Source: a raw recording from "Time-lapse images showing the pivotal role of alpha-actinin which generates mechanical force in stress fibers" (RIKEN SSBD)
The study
Mouse C2C12 myoblasts express either an shRNA against all four isoforms of the actin crosslinker alpha-actinin (a knockdown, not a knockout) or a non-targeting shRNA. The dataset holds confocal time-lapse of stress fibers, FRAP of GFP-actin, and 4-hour phase-contrast migration movies on glass or soft (2.3 kPa) polyacrylamide gel.

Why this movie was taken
It is one of several control recordings in a single-cell migration assay, made for comparison with knockdown cells. Live cells with the non-targeting shRNA were seeded sparsely on fibronectin-coated glass and grown overnight. Grey is phase contrast (Nikon BioStation IM, 37 C, 5% CO2); there is no fluorescent marker. Single panel, 25 frames, 10 min apart, 0 to 240 min; 0.441 µm per pixel, field 353 x 265 µm. No stimulus or drug is recorded. Seven focal planes 2 µm apart were taken; one plane, the sharpest overall, is shown throughout. Contrast is fixed, so bright halos can clip; there is no drift or background correction. Stationary blurred rings or shading are probably out-of-focus material or optics, and whole-field brightness changes are probably instrumental (both inferred). The recording was not selected for any event.

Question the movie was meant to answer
How do control myoblasts behave on glass over four hours, in shape and position?

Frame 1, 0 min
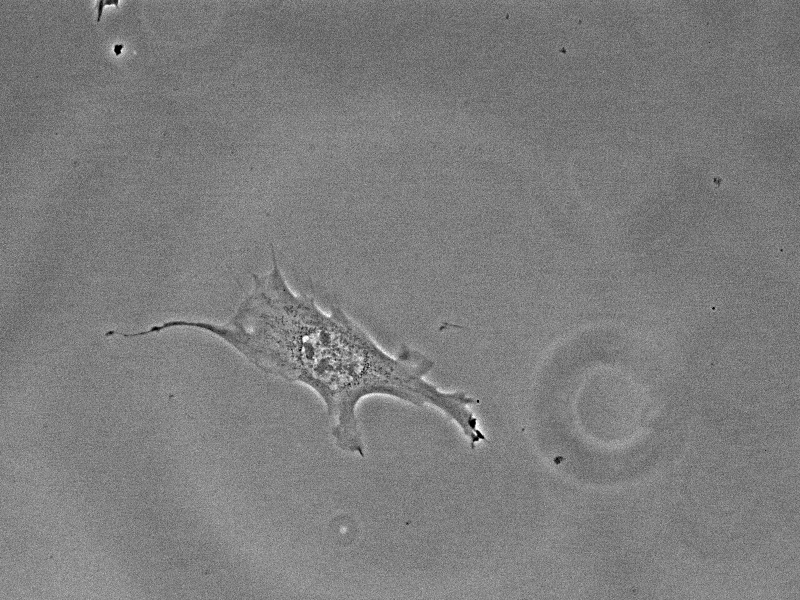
A single C2C12 myoblast, the proliferating precursor of skeletal muscle, is spread on fibronectin-coated glass with no neighbour touching it; only the tip of another cell shows at the field's edge. Cells like this crawl by polymerising actin into lamellipodia and filopodia, gripping fibronectin through integrin adhesions, and pulling with myosin II along stress fibers until the rear adhesions give way. Alpha-actinin crosslinks those actin filaments and helps link them to adhesions. This cell carries the non-targeting shRNA, so its alpha-actinin should be normal, and it sets the baseline of shape change and displacement for the knockdown. Phase contrast shows neither actin nor adhesions, so both must be inferred from the outline.

At the start the myoblast is well spread, multipolar and probably under tension. It spans roughly 170 µm, and its edge bows smoothly inward between protruding arms, as expected when a contractile cortex is strung between a few firm anchor points. One process is drawn into a thin, beaded, tail-like strand about 55 µm long, which could be retracting or stably anchored; opposite it is a broader arm, and a shorter side arm ends in a small, flattened foot. Fine spikes along one flank could be filopodia or retraction fibers. The nucleus, with dark nucleoli, sits centrally among granular organelles, so a single frame does not settle which end leads.

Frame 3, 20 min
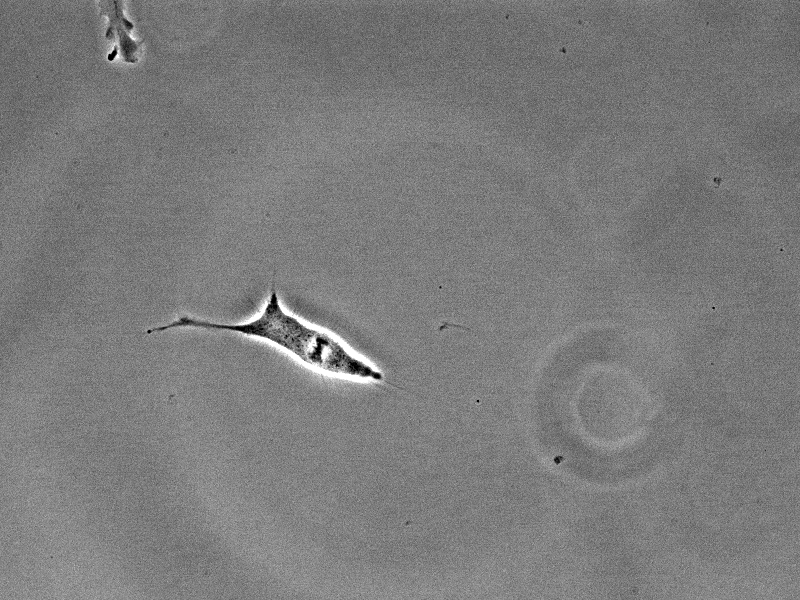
The myoblast has entered mitosis, so its retraction is mitotic rounding rather than a migration step. The nucleus first turned granular inside a still clear outline while most nucleoli faded, as in prophase chromatin condensation. Within the next 10 minutes a dark chromosome band appeared across the long axis, flanked by clear zones that are probably the spindle, so the cell is in late prometaphase or metaphase. The shape at 0 min was therefore probably already premitotic and is a poor guide to migration polarity.

The side arm and broad arm began withdrawing together, each by about 15 µm in the first 10 minutes; then both collapsed with the flat margins, reducing the span from about 170 to 105 µm. The tail resisted longer: its tip advanced about 5 µm and budded a small side foot by 10 min, then drew in about 22 µm. The strong halo shows that the body has thickened. In other cells, Cdk1–cyclin B triggers kindlin loss and focal adhesion disassembly (PMC9106588) while Ect2, RhoA and myosin stiffen the cortex (PMC3763371); that probably applies here. Fine retraction fibers, a shortened tail and one spike persist, so rounding is incomplete.

The neighbour at the field's edge reaches further in.

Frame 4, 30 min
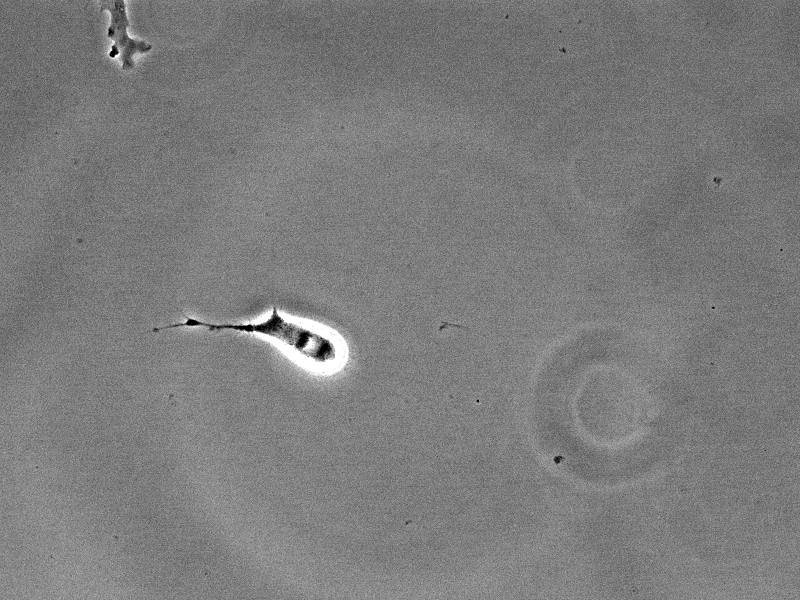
The myoblast has entered anaphase: the single chromosome plate has become two parallel dark bands about 10 µm apart, with a clear spindle midzone between them. The plate at 20 min was therefore probably at or near metaphase. Separase has presumably cut cohesin, letting spindle microtubules pull the sisters apart. The bands separate along the cell's long axis, and their midpoint stays within a few micrometres of the old plate. No cleavage furrow shows yet.

Rounding continued unevenly. The end opposite the tail withdrew about 20 µm into a blunt, thick dome, probably as cortical myosin pulled against weakened adhesions, so the body's centre shifted without crawling. The tail remains attached but has become thinner and beaded, and the spike has shortened. In other cells, such lasting attachments help orient the spindle and guide respreading; the axis here fits, but does not prove that.

The neighbour at the edge has extended a short side protrusion.

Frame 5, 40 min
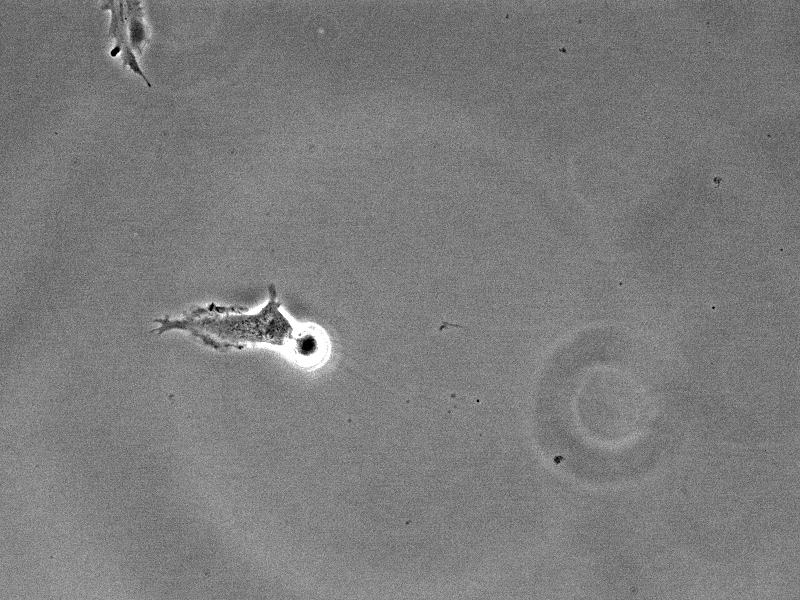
The myoblast has gone through cytokinesis within these 10 minutes: a deep constriction now separates two daughters, each with one of the segregated chromosome sets. In other animal cells, Ect2 recruited to the midzone activates RhoA, and an actomyosin ring closes the furrow (PMC3763371). The constriction lies about 8 µm nearer the tail than the midzone did, and the sister's chromosomes have shifted about 7 µm the same way, so the body was probably hauled toward its anchored end as it divided. A thin cytoplasmic bridge probably still joins the daughters, as abscission usually takes much longer.

The daughters are leaving mitosis at different paces. The tail-side daughter has already flattened into a granular sheet about 60 µm long, with dark, ruffle-like margins on both sides of the former strand, whose anchored tip has barely moved. Its lasting attachments probably gave this daughter a ready track for integrin adhesion and Rac-driven protrusion; in other cells, daughters respread along retraction fibers left by the mother (PMC7614879). The spike has also widened and lengthened. Her sister, lacking such a broad foothold, remains a tall ball with a strong halo that leaves only a dark, unresolved core.

The neighbour has advanced a pointed process further into the field.

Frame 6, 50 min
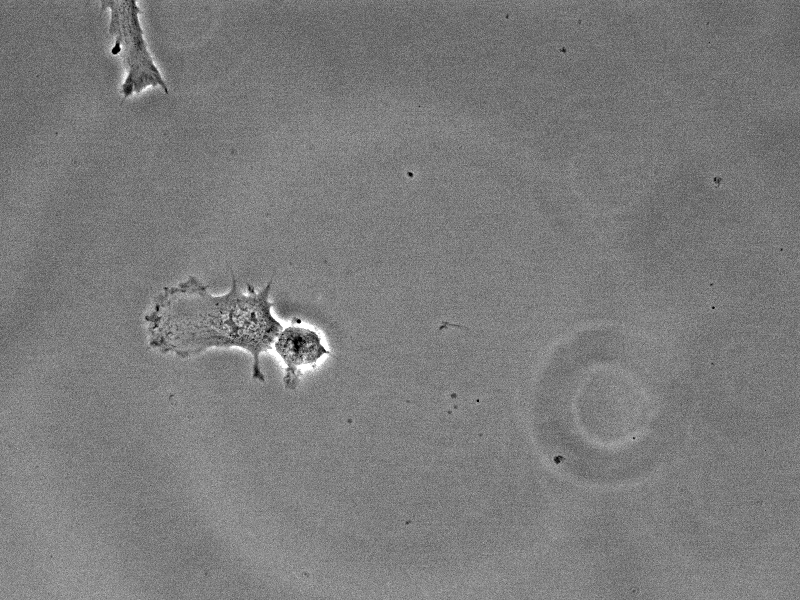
Both daughters are now respreading, but the tail-side daughter is also polarising, with a broad front facing directly away from its sister. Its two ruffle-like margins have merged around the former tail strand into one fan about 35 µm wide. The fan's edge lies only about 3 µm beyond the old tail tip, so the gain is mostly sideways: the anchored strand probably served as a scaffold for Arp2/3-driven lamellipodium growth. The dark, irregular rim suggests ruffling. Spikes line the flanks near the sister, one ending in a flattened foot that may be a new adhesion.

The sister has begun flattening too, so its lag is a delay rather than a block. Its halo has shrunk, showing granular cytoplasm, and it has put out a pointed tip and a small foot while its centre has barely moved. The dark central patch may be chromatin. The daughters still touch at a narrow waist, so abscission cannot be judged.

The neighbour's pointed process has splayed into a forked, broader end, probably its leading edge.

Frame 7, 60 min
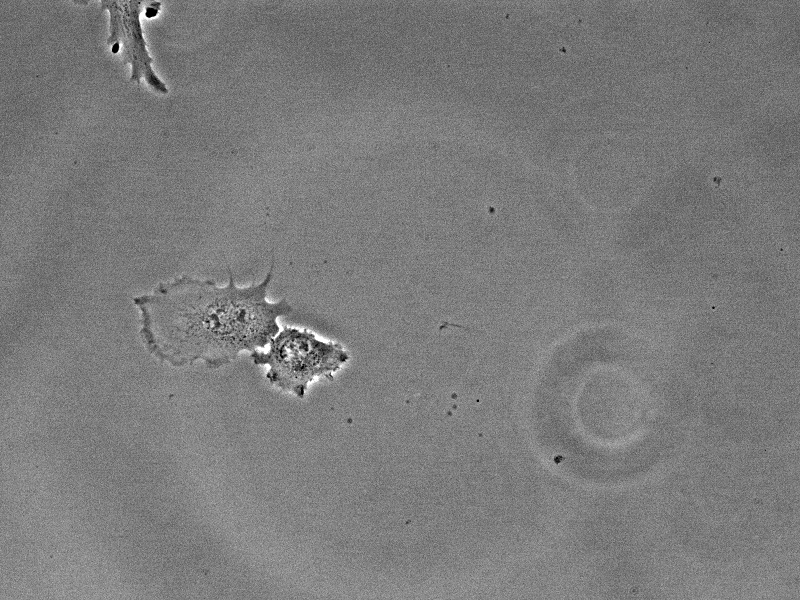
Both daughters are returning to interphase, as reforming nuclei now accompany the spreading. Discrete dark bodies, probably nucleoli, stand out in the tail-side daughter's nuclear region, and the sister's former dark centre has given way to a rounded, clearer nucleus. Chromatin is therefore probably decondensing inside rebuilt envelopes.

The tail-side daughter has thinned further. Its fan has grown to about 39 µm wide, mostly by filling the concave flanks, and one leading corner has advanced about 5 µm. The nuclear region has shifted roughly 7 µm toward the fan, as expected if actomyosin or microtubule motors are recentring it in the enlarged cell. The flank foot near the sister has drawn in, leaving at most a dark stub beside the junction, so any adhesion there held only briefly; the opposite spikes persist, with cytoplasm webbed between them.

The sister is catching up: ruffled margins replace most of its halo, and its tip has moved about 8 µm away from its twin. Their junction remains narrow, leaving abscission unresolved.

The neighbour has lost one prong, so its fork was exploratory rather than a stable front.

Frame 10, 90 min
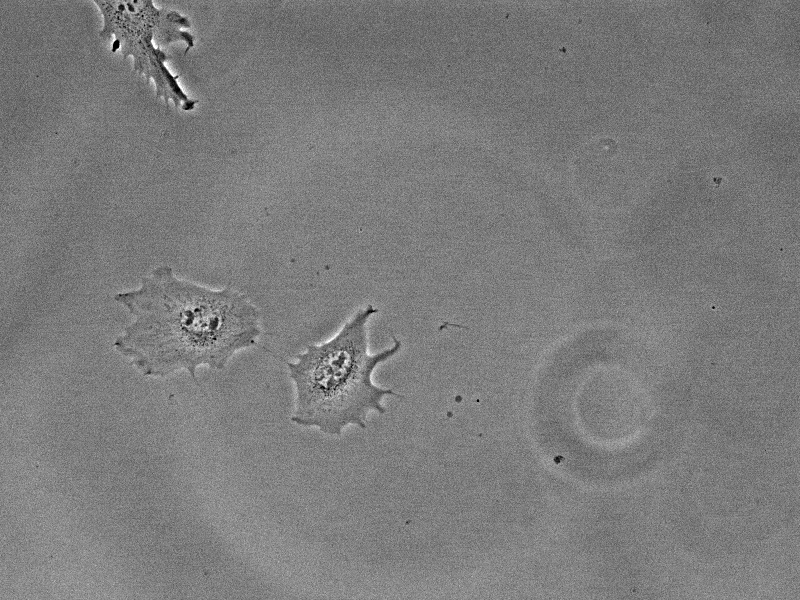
The daughters are pulling apart as interphase cells, drawing the last connection between them into a thread. Their nuclei, now with bold nucleoli, have separated from about 34 to 62 µm, the sister moving more. At 70 min a dark, narrow junction still joined them; since then it has stretched to about 18 µm and faded. The dark dot at its tail-side end could be a midbody, so traction on fibronectin is probably straining the bridge. A retraction fiber could look similar, and phase contrast cannot show whether abscission is complete.

The sister overcame her delay: by 70 min she had fanned outward with a ruffled rim, but by 90 min that front had broken into several arms with concave edges between them. Her twin's smooth front has likewise become scalloped, while its rear withdrew about 7 µm. Both have probably moved from Rac-driven spreading towards myosin tension between discrete adhesions.

The neighbour's tip advanced mostly by 70 min, then held while granular cytoplasm followed and a side protrusion grew.

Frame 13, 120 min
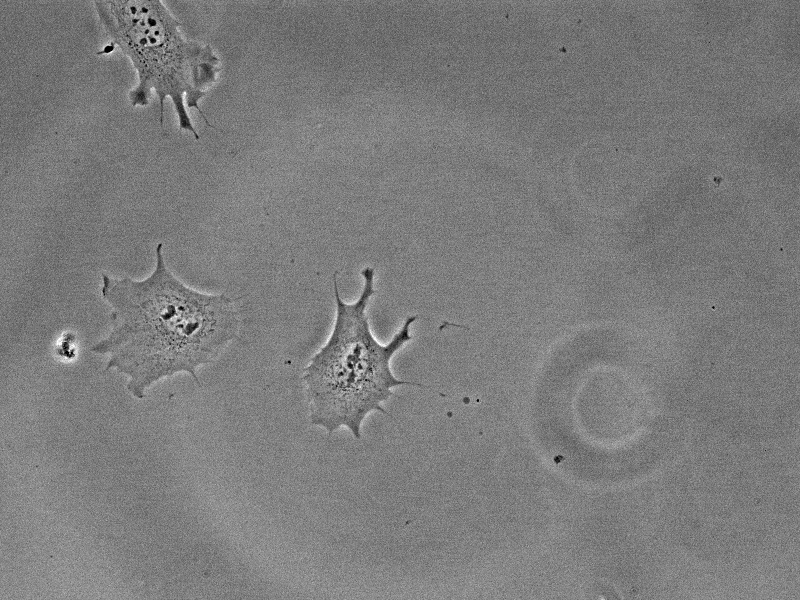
The daughters have probably completed abscission and now move as separate cells. At 100 min the thread was a barely detectable trace, with the dark dot still on the tail-side daughter's edge. By 110 min the dot had jumped about 15 µm along the bridge line, with no thread detectable behind it, and by 120 min it lay about 20 µm along, some 8 µm from the sister. A stretched bridge cut on the tail-side flank of the midbody would behave like this, the remnant recoiling on strand still held by the sister. In other animal cells, one flank is usually cut first and the other later, freeing the remnant (PMC9730121). Loose debris is still possible.

Their nuclei have separated from about 62 to 80 µm, each moving about 10 µm. The tail-side daughter crawls away from her twin: her front extends as her rear withdraws, leaving fine probable retraction fibers. A filopodium-like spike on her flank thickened, perhaps as adhesions stabilised it. The sister has elongated sideways to the division axis, behind thin competing arms, so her polarity is unsettled.

The neighbour has advanced, bringing its nucleus into view. Its broad ruffling tip collapsed into spikes as a new side ruffle formed, so protrusion keeps shifting.

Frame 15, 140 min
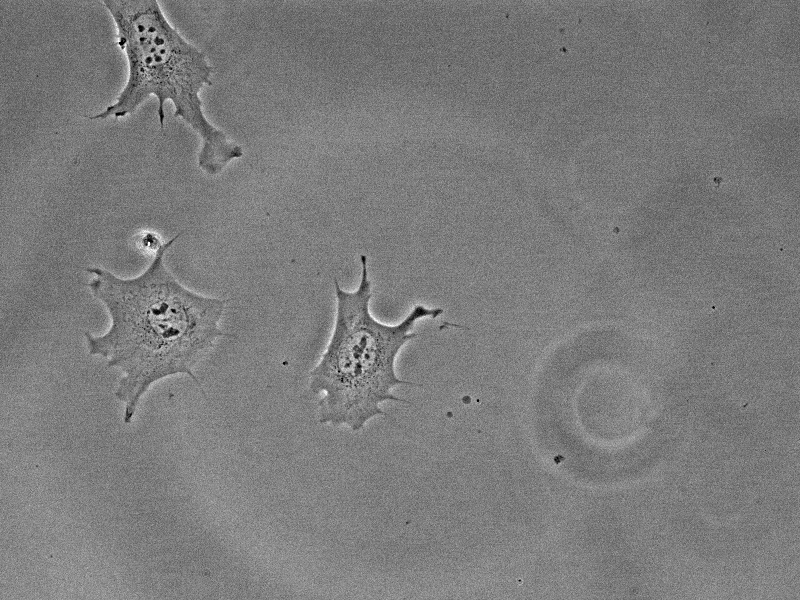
The separated daughters are reshaping their fronts into arms. The tail-side daughter's nucleus moved about 6 µm straight away from her twin and her rear withdrew similarly, but her front advanced only at its edges. The middle of the front stayed where it was at 120 min, already slightly concave, while the arms beside it grew up to about 7 µm, leaving a deep notch about 12 µm from mouth to base; a process to one side also grew about 12 µm. Myosin tension along a weakly adherent margin could hold the middle back, although floating debris sat on that spot at 130 min and could have disturbed it.

The sister's flank arm lengthened about 13 µm and her nucleus shifted about 5 µm toward her arms as the broad sheet opposite drew in slightly, suggesting that polarity is emerging.

The suspected midbody remnant barely moved while the sister's margin withdrew, so a residual bridge is no longer evidently pulling it.

The neighbour shows front competition: one lamella broadened by 130 min, then collapsed to a narrow arm as the opposite arm advanced about 17 µm and fanned out, perhaps as Rac activity shifted between them.

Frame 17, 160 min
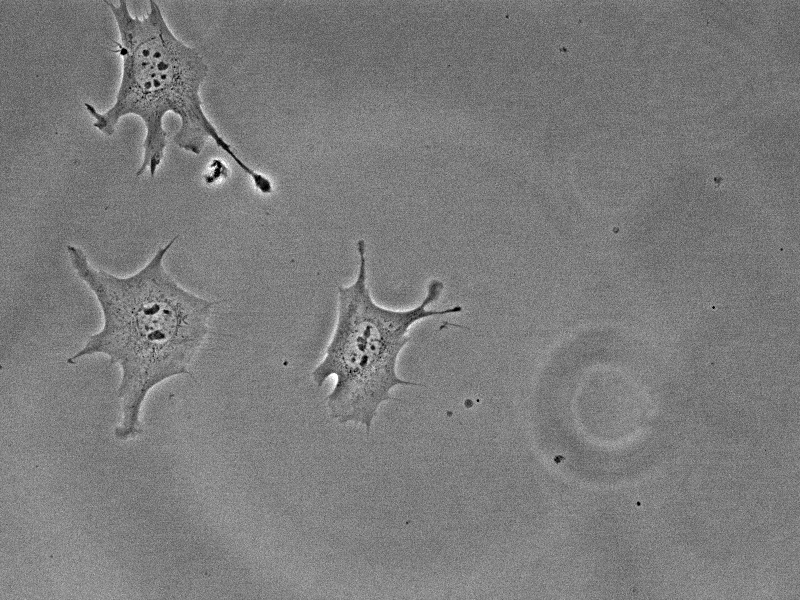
Both daughters are now crawling persistently, on diverging paths, and their nuclei have separated from about 85 to 92 µm. The tail-side daughter's two arms grew roughly 10–14 µm and stayed spread around the notch as her rear withdrew and her nucleus advanced about 5 µm. The notch lasts with no debris touching it, favouring tension between anchored arms over disturbance.

The sister's polarity is firmer: her nucleus moved another 5 µm or so toward her arms, and the flank arm lengthened about 9 µm and forked. At her rear, a bright spot opened into a notch, perhaps because myosin tension pulled apart a thin, weakly adherent sheet. The suspected midbody remnant has stayed put, so it is probably stuck to the glass.

The neighbour's leading fan contracted into a ruffled process by 150 min, then a thin strand with a thick, haloed tip. That tip still moved about 16 µm outward, so this is not simple retraction. Meanwhile a central spike fanned out and became a broader arm, and the nucleus advanced about 11 µm.

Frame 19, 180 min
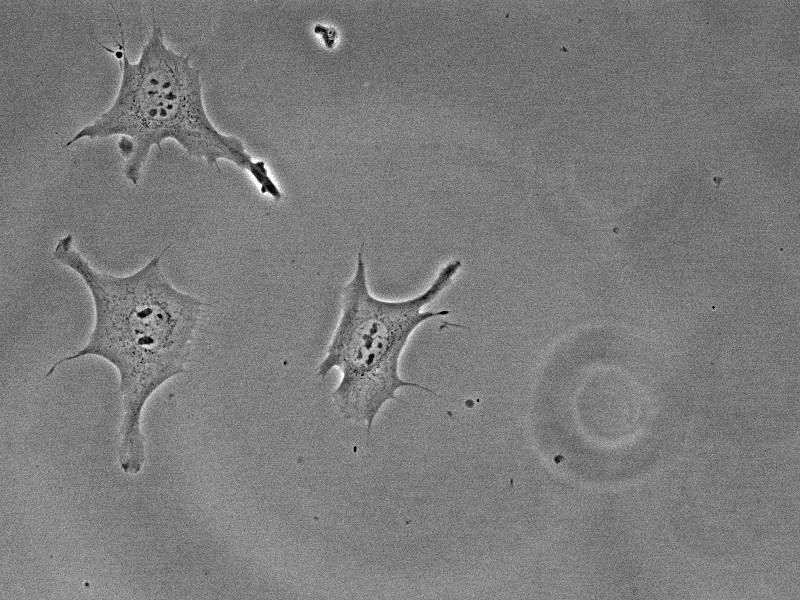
All three myoblasts are now crawling with their leading arms more clearly chosen, and the daughters keep diverging: each nucleus moved about 4 µm outward, taking their separation from about 92 to 99 µm. The tail-side daughter's lower arm lengthened about 15 µm, and her upper arm advanced about 5 µm and ended in a dark, probably ruffling tip. The short process between them became longer and thinner. Her rear margin drew in, with fine probable retraction fibers trailing toward the sister.

The sister resolved her fork: one prong grew about 14 µm and thickened while the other shortened. The winner probably gained firmer adhesions or more Rac-driven actin assembly. Her rear notch became shallower, so it was not a spreading tear.

The neighbour's strand filled into a lamella by 170 min with its tip almost fixed, suggesting an anchored scaffold. By 180 min the lamella had narrowed behind a thick, haloed tip, perhaps folded ruffles or attached debris. Her rear tapered as her nucleus advanced about 11 µm, linking traction to body movement.

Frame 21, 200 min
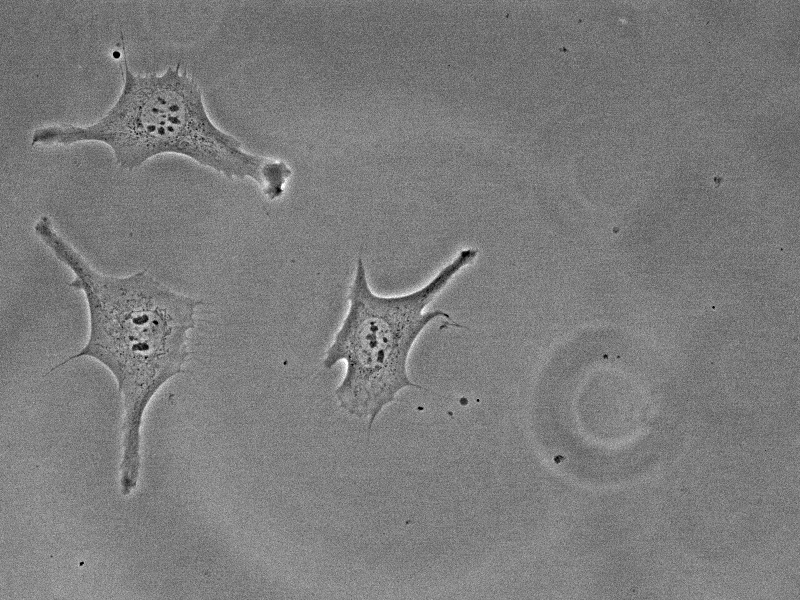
All three myoblasts keep crawling, but the neighbour best shows traction translocating a whole cell. Her rear gave way in about 18 µm of retraction, leaving a serrated edge with fine probable retraction fibers, and her nucleus followed by about 9 µm. Her central arm thinned at its base by 190 min and was gone by 200, while the arm beside it grew about 15 µm, mostly in that second step. The two may compete for actin and membrane. Her thick tip was flat at 190 min and thick again by 200 with little net advance. Lifting ruffles could explain this, though debris may have detached first.

The tail-side daughter's arms lengthened about 13 and 10 µm and slimmed, as a rear corner withdrew and her nucleus moved about 4 µm. She is stretching between two opposed fronts, which probably slows her.

The sister's winning arm gained about 8 µm and her rear spikes shortened, but her nucleus barely moved: extension is outpacing body transport. The daughters' nuclei are now about 102 µm apart.

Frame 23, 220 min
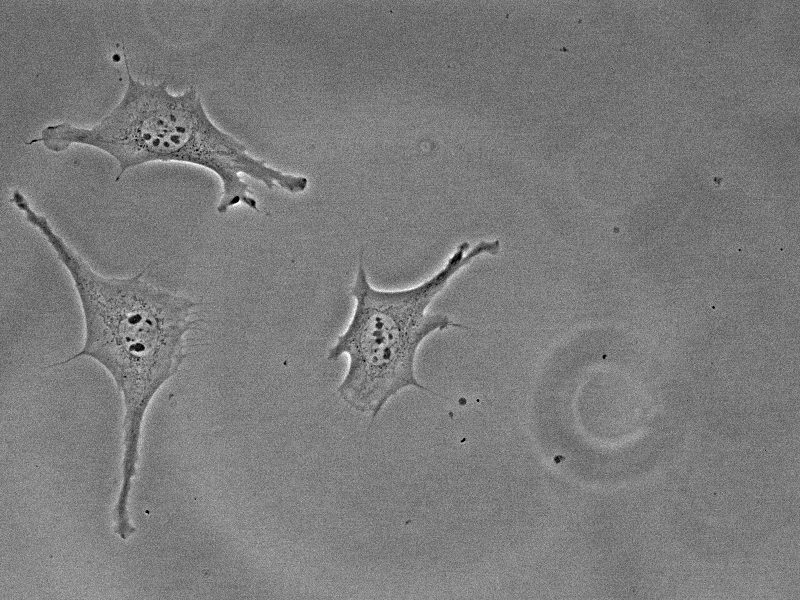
The tail-side daughter has become a stretched, nearly stalled cell: her upper and lower arms lengthened about 15 and 19 µm, yet her nucleus moved only about 2 µm. Her rear margin drew in slightly, leaving many probable retraction fibers. Opposed tractions are probably cancelling, with cytoplasm and membrane drawn into ever thinner arms.

Her sister is polarised toward one main arm but carries her body hardly faster. Her leading tip gained about 14 µm by 210 min, then held as a thick, probably ruffling patch formed behind it. Meanwhile her rear sheet withdrew about 6 µm and her nucleus advanced about 3 µm, so extension still outpaces body transport. The daughters' nuclei are now about 106 µm apart.

The neighbour rebuilt her front: by 210 min the thick tip had compacted into a dark ball beside a new thin prong, while a side lamella opened behind it. By 220 min the ball was gone, the prong had broadened and the lamella had collapsed into two thick-ended spikes. Ruffles folding or debris leaving could both explain the ball. Her nucleus moved about 7 µm at a steady pace, as the arm at her other end thinned to a strand and then filled into a small fan.

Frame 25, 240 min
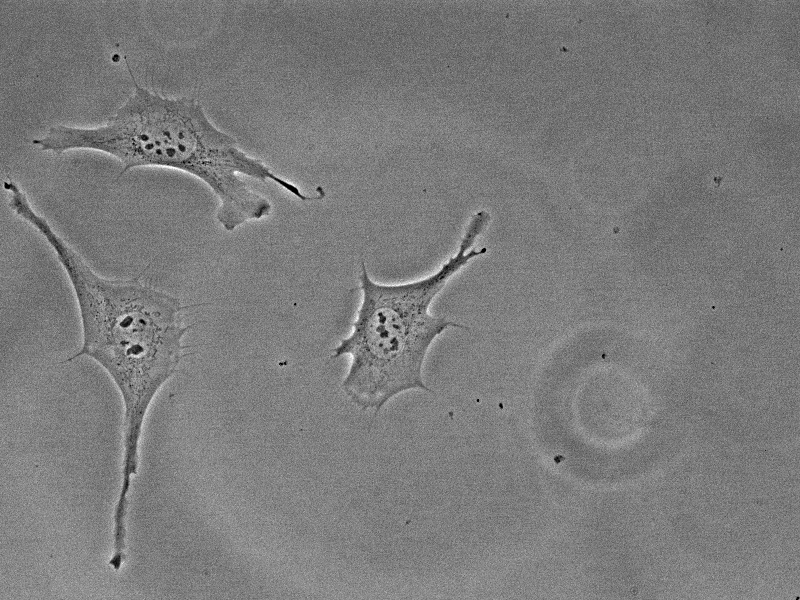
The neighbour has switched fronts again. One leading arm opened into a fan by 230 min, then collapsed by 240 into a thick, dark strand with a thin curled end still stuck ahead. Meanwhile her two side spikes filled into a ruffling lamella, so that earlier collapse was only temporary. Because no debris visibly arrived, folding of membrane and cytoplasm now better explains her recurring thick tips. The arm at her other end also fanned out, coming within about 10 µm of the tail-side daughter's upper arm at 230 min, then narrowed by 240. Contact inhibition could do this, but no contact was seen and her fans often collapse unprompted. Her nucleus, widened along the line between her arms, moved only about 5 µm, as her far flank withdrew onto fine probable retraction fibers.

The sister's arm forked near its end: a new prong broadened about 14 µm from the old tip, which drew back about 6 µm, turning her front. Her nucleus followed by about 4 µm. The arm that won at 180 min still leads, but its tip is being replaced.

The tail-side daughter stretched further, her lower arm gaining about 14 µm and her upper arm about 6 µm while her nucleus moved only about 2 µm.

The daughters' nuclei end about 111 µm apart. This baseline combines mitosis, respreading and crawling through repeatedly replaced fronts, so it should not be read as migration alone.

